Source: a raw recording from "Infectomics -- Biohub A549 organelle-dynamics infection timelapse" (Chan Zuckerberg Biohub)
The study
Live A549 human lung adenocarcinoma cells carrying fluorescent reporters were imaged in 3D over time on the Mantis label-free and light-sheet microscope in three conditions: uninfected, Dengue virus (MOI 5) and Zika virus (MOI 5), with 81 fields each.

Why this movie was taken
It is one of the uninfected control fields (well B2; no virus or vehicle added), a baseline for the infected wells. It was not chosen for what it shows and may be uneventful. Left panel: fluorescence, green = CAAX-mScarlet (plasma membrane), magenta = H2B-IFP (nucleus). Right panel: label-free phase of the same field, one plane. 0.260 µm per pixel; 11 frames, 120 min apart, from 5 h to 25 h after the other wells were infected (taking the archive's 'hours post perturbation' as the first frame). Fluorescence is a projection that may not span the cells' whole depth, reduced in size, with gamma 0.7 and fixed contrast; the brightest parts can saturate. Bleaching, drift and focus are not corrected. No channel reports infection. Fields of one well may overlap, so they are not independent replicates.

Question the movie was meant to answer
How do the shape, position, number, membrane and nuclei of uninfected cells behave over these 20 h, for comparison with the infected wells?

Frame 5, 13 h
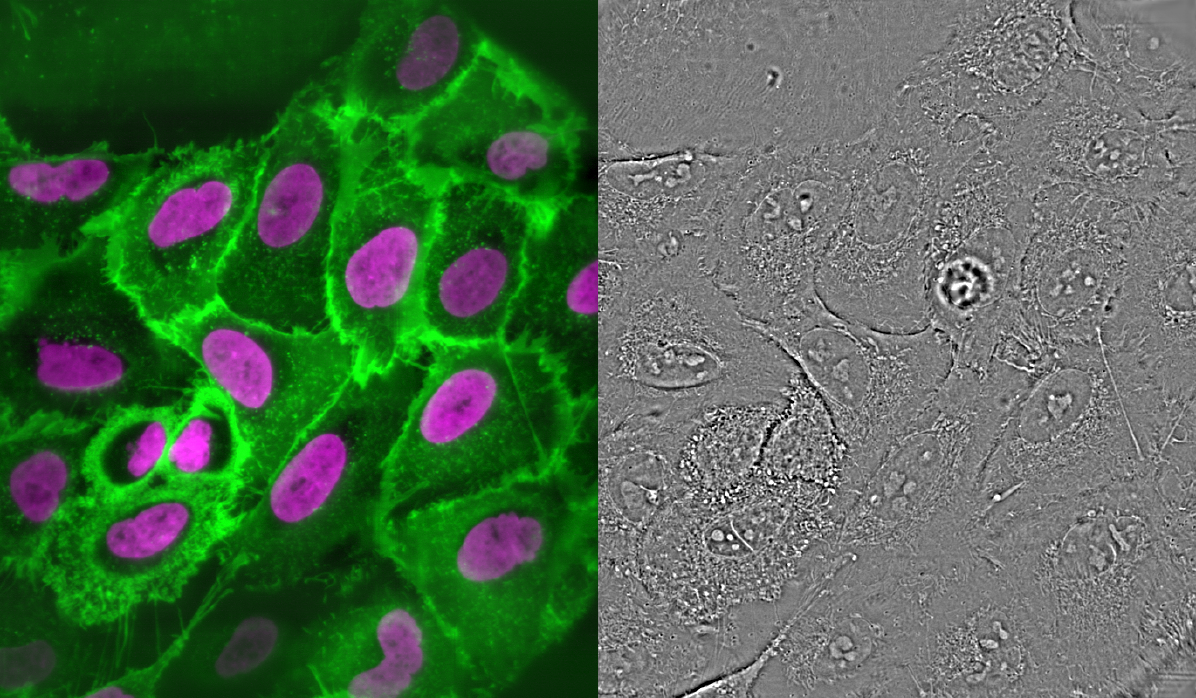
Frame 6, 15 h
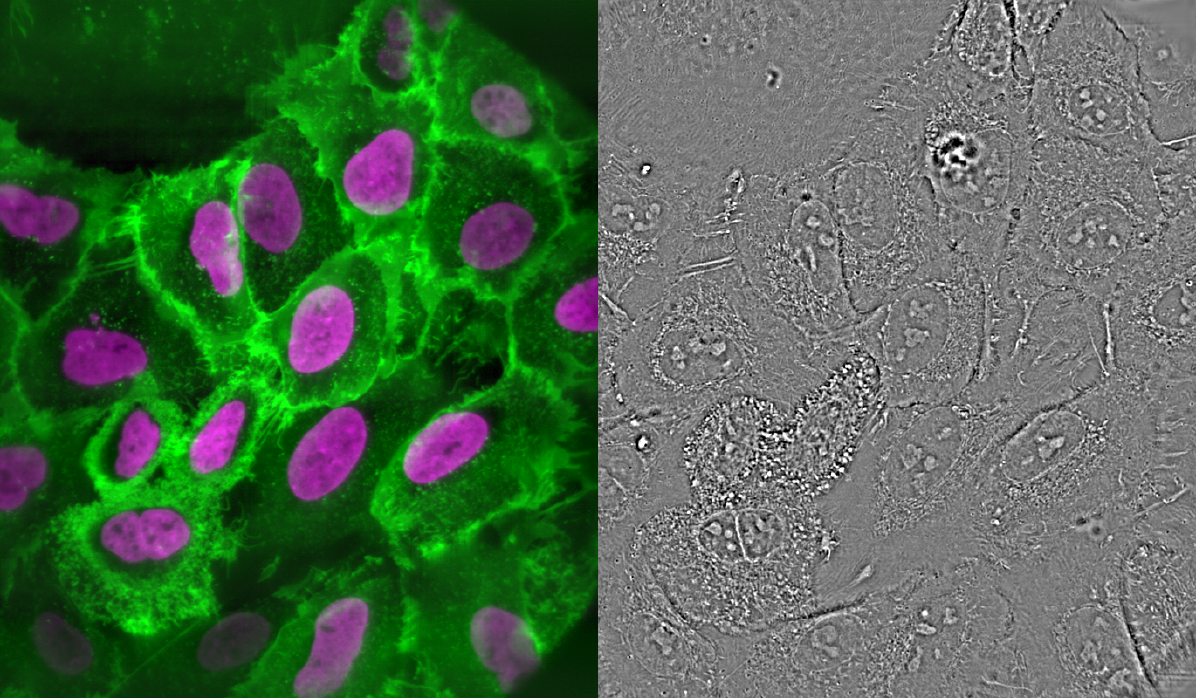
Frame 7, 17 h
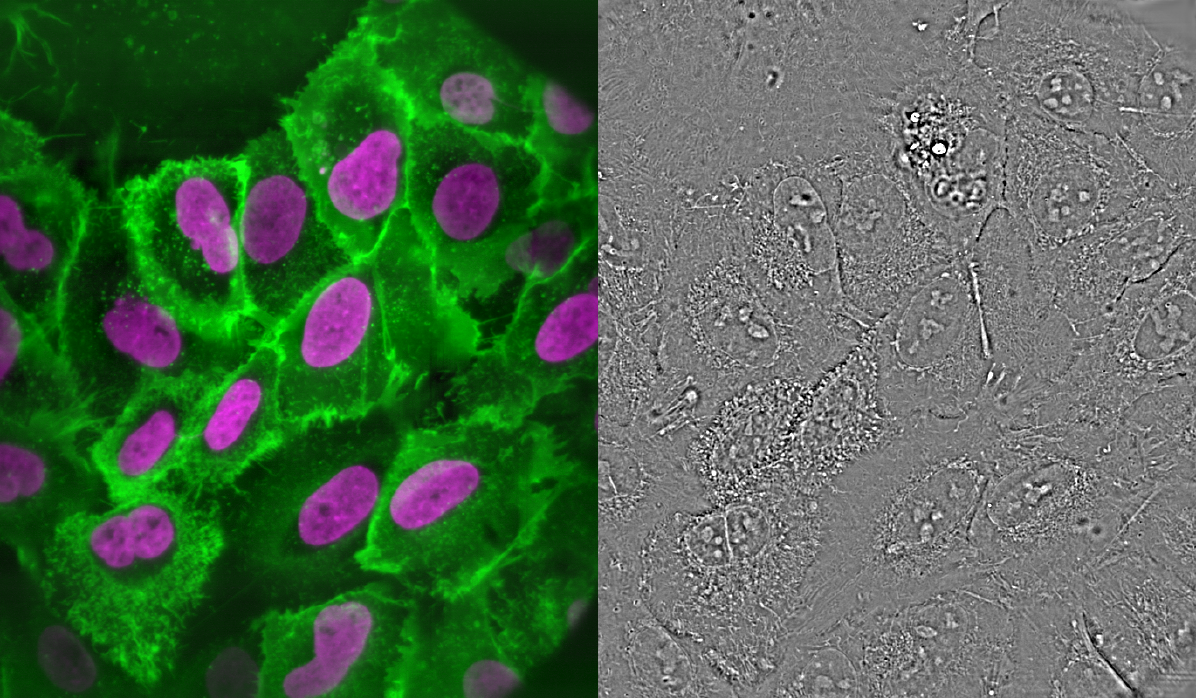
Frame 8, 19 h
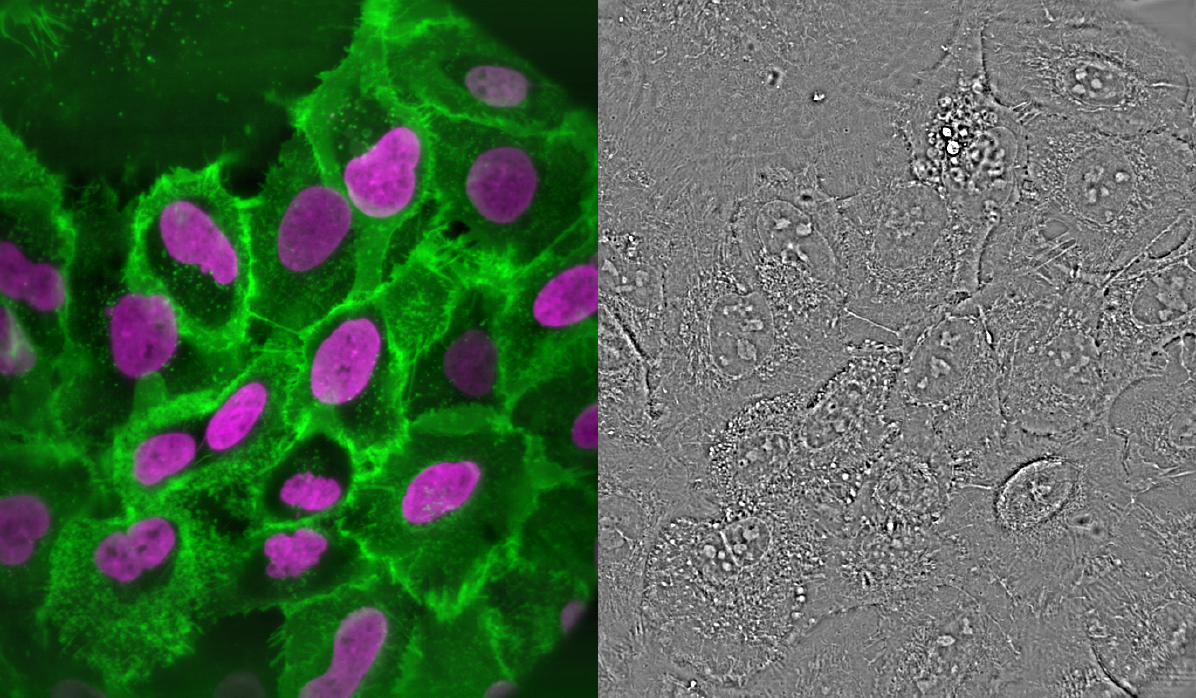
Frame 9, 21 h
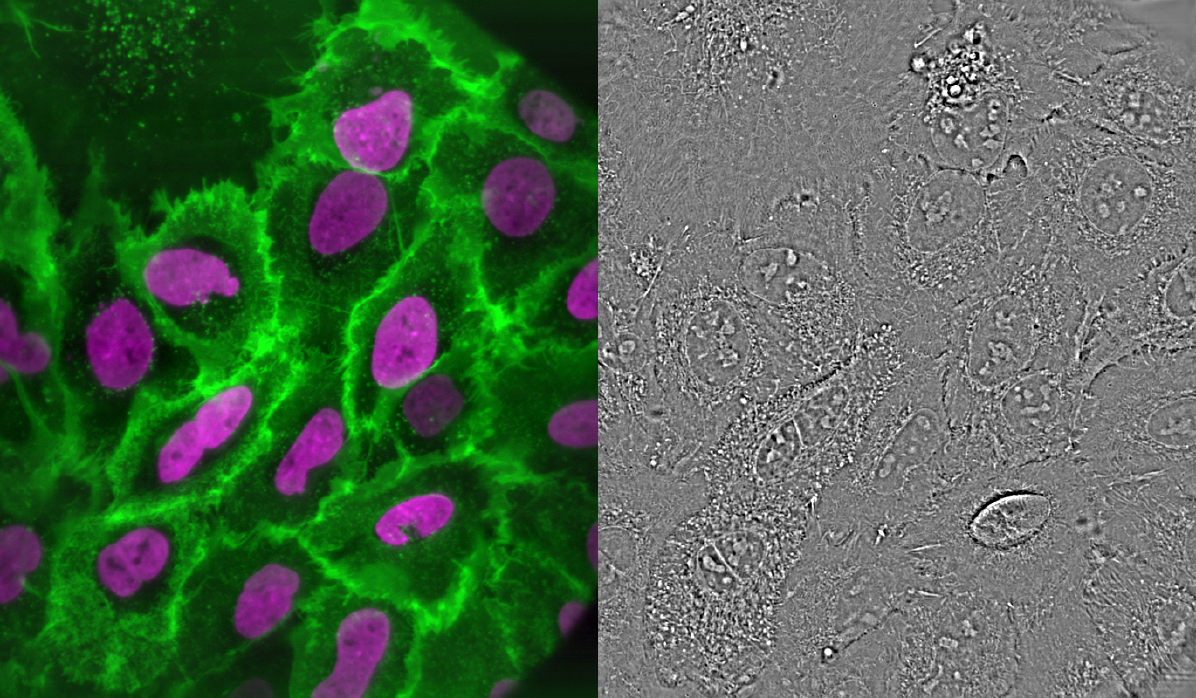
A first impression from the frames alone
Chromatin threads join two separate nuclear pairs, and one thread shortens before its nuclei come together. An H2B thread about 8 µm long spans the cleft between daughters at 15 h, persists at 17 h and is about 2 µm long at 19 h, before the nuclei abut at 21 h. A second edge pair carries a longer thread at 15-17 h. Chromatin bridges are known to delay abscission and can lead to furrow regression. The unusual part is shortening without visible breakage after the nuclei had reached smooth interphase shapes. Bridge tension might pull the nuclei together, or furrow opening might simply let them approach. Two bridges in one untreated field of some 20 cells suggest a notable background of segregation error.

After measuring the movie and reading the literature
DNA threads persist while failed sister cells rejoin
In two untreated lung cancer cells, a thin DNA thread between newly formed sister nuclei stayed visible while the membrane between them disappeared and the nuclei moved side by side; whether the thread pulled them is untested.

What cannot be shown comes first: nothing here tests whether the DNA thread pulls the nuclei, or whether it made division fail. That needs imaging every few minutes and cutting the thread.

The threads are real. In the main movie a granular cell divides between 11 and 13 h, its H2B conserved (1960 to 2068). At 15, 17 and 19 h a fine H2B line joins the daughters, 8.8, 7.4 and 3.5 µm long; at 21 h the nuclei touch. At 15 and 17 h the line stands above both flanks along its whole length; at 19 h nuclear halo weakens that test, though the line is visible. A second thread lies about 123 µm away, not beside the first, and leaves the imaged volume.

A second followable pair, in control field 003000, has a thread of about 30 µm that stays continuous from 15 to 21 h. Membrane along it falls from 0.43 at 17 h to 0.21 at 19 h, near background, with the nuclei still 36 µm apart. By 21 h the thread is 4.4 µm and unbroken, and at 23-25 h the nuclei abut. One nucleus moved about 23 µm while neighbours stayed put.

So 2 of 2 followable threaded pairs end side by side with no membrane left between them. This is best read as a chromatin bridge followed by furrow regression. Membrane loss clearly comes before approach in 1 of 2: in the main pair, membrane remains at 17 h and both changes fall between 17 and 19 h. The main pair's thread also shortened slightly while membrane remained. That and its lack of breakage fit tension; its curvature, and lengthening from 31 to 35 µm in 003000 before collapse, do not require it. One neighbouring cell also lost its cleft and its nuclei met without a visible thread, but they touched while membrane signal was still present and a short thread could be hidden.

Could imaging create this? Projection can overlay objects at different depths and shorten apparent distances, and could hide a tilted membrane. It cannot easily make a line ending on the same two nuclei over several frames that then shortens as they meet. Two-hour sampling hides order and brief breaks.

The kind of event is known: Pampalona and colleagues filmed unbroken bridges, late furrow regression and binucleate cells 4.6-12 h after anaphase. The record has no paper. What remains is a spontaneous example in untreated A549 cells, useful as a warning that infected wells need a baseline. Threads were accepted in 2 of 5 control fields, all from one well, and 0 of 1 Dengue field; no rate was measured.

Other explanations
1. Elastic bridge tension pulls nuclei together (reader's first option). Not supported, not excluded; ~15-20% as main driver. For: thread shortens without visible breakage in 2 of 2 pairs; in A it already shortens 8.8 to 7.4 µm from 15 to 17 h while membrane remains; bridge nuclei are under tension elsewhere (PMC12528419). Against: in 003000 the thread did not bring the nuclei together between 11 and 19 h until the membrane was nearly gone, and it lengthened 31 to 35 µm from 17 to 19 h; threads are not strictly straight (chord/length 0.94-0.95 in A; S-curve at 19 h in 003000). Release of a stretched tether would also give approach after opening, so order alone cannot decide.
2. Opening lets nuclei gather by ordinary means (cytoskeleton, cell shape). ~70% as main driver. Supporting comparator, n=1: the lower granular cell divided by 7 h (gap 3.0 µm, cleft green 0.92), nuclei touching at 9 h with membrane signal still 0.59 between them, and no cleft membrane at 11 h, with no visible thread. Weak, because the gap was small enough to hide a thread; and here nuclei touched BEFORE the membrane was gone, against a strict open-first order.
3. Overlap, bleed-through or membrane tube: <3% given a check and separate channel profiles.
4. Fusion of unrelated cells: <5%; H2B conservation supports sisters in A.
5. Thread breaks before nuclei meet: not seen at any sampled frame, but a break and recoil within a 2 h interval can only be excluded where a thread still spans the gap (21 h in 003000; by eye at 19 h in A). Open for B.

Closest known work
Nearest: PMC3343085 (Pampalona 2012, opened). H2B-GFP imaging of human mammary epithelial cells: unbroken bridges persist, furrow regresses, binucleate cells form in 3 of 14 bleomycin-treated hTERT cells followed up to 22 h, 4.6-12.0 h after anaphase; strings seen at 21.3 h. Same: bridge, late regression, binucleate result, similar time. Differs: telomere-eroded or bleomycin-treated cells, no live membrane marker in the passages read; thread length against nuclear distance is not described there, though the Video S1 caption suggests the same sequence (video not seen). Left as new: only a spontaneous case in untreated reporter A549 cells, with membrane and chromatin together.
PMC8699595 (opened): review; furrow regression a known outcome, actomyosin forces break bridges.
PMC12528419 (opened): nuclei joined by bridges under tension; no pulling-together in passages read.
PMC12217976 (opened): BLM loss, abandoned cytokinesis, binucleation.
PMC8505897 (opened): CRISPR-made bridges, some lasting into interphase.
Steigemann 2009 and Umbreit 2020 seen only as citations.

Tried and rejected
Automatic ridge detector: a check gave no output; a check found known threads in some frames but missed 003000 at 15 and 19 h and returned many edge and membrane hits, so it was not used to count; montages were read by eye. Integrated thread intensity not interpreted. No frequency of bridges per division was measured, so the reader's 'notable background of segregation error' is untested. My first draft said furrow opening largely precedes approach in both pairs; a check showed residual membrane (0.69) at 17 h in A, so that is now claimed for 003000 only. H2B ratios in 003000 fluctuate between frames (for example left nucleus 965 to 565 to 854) and were not used.

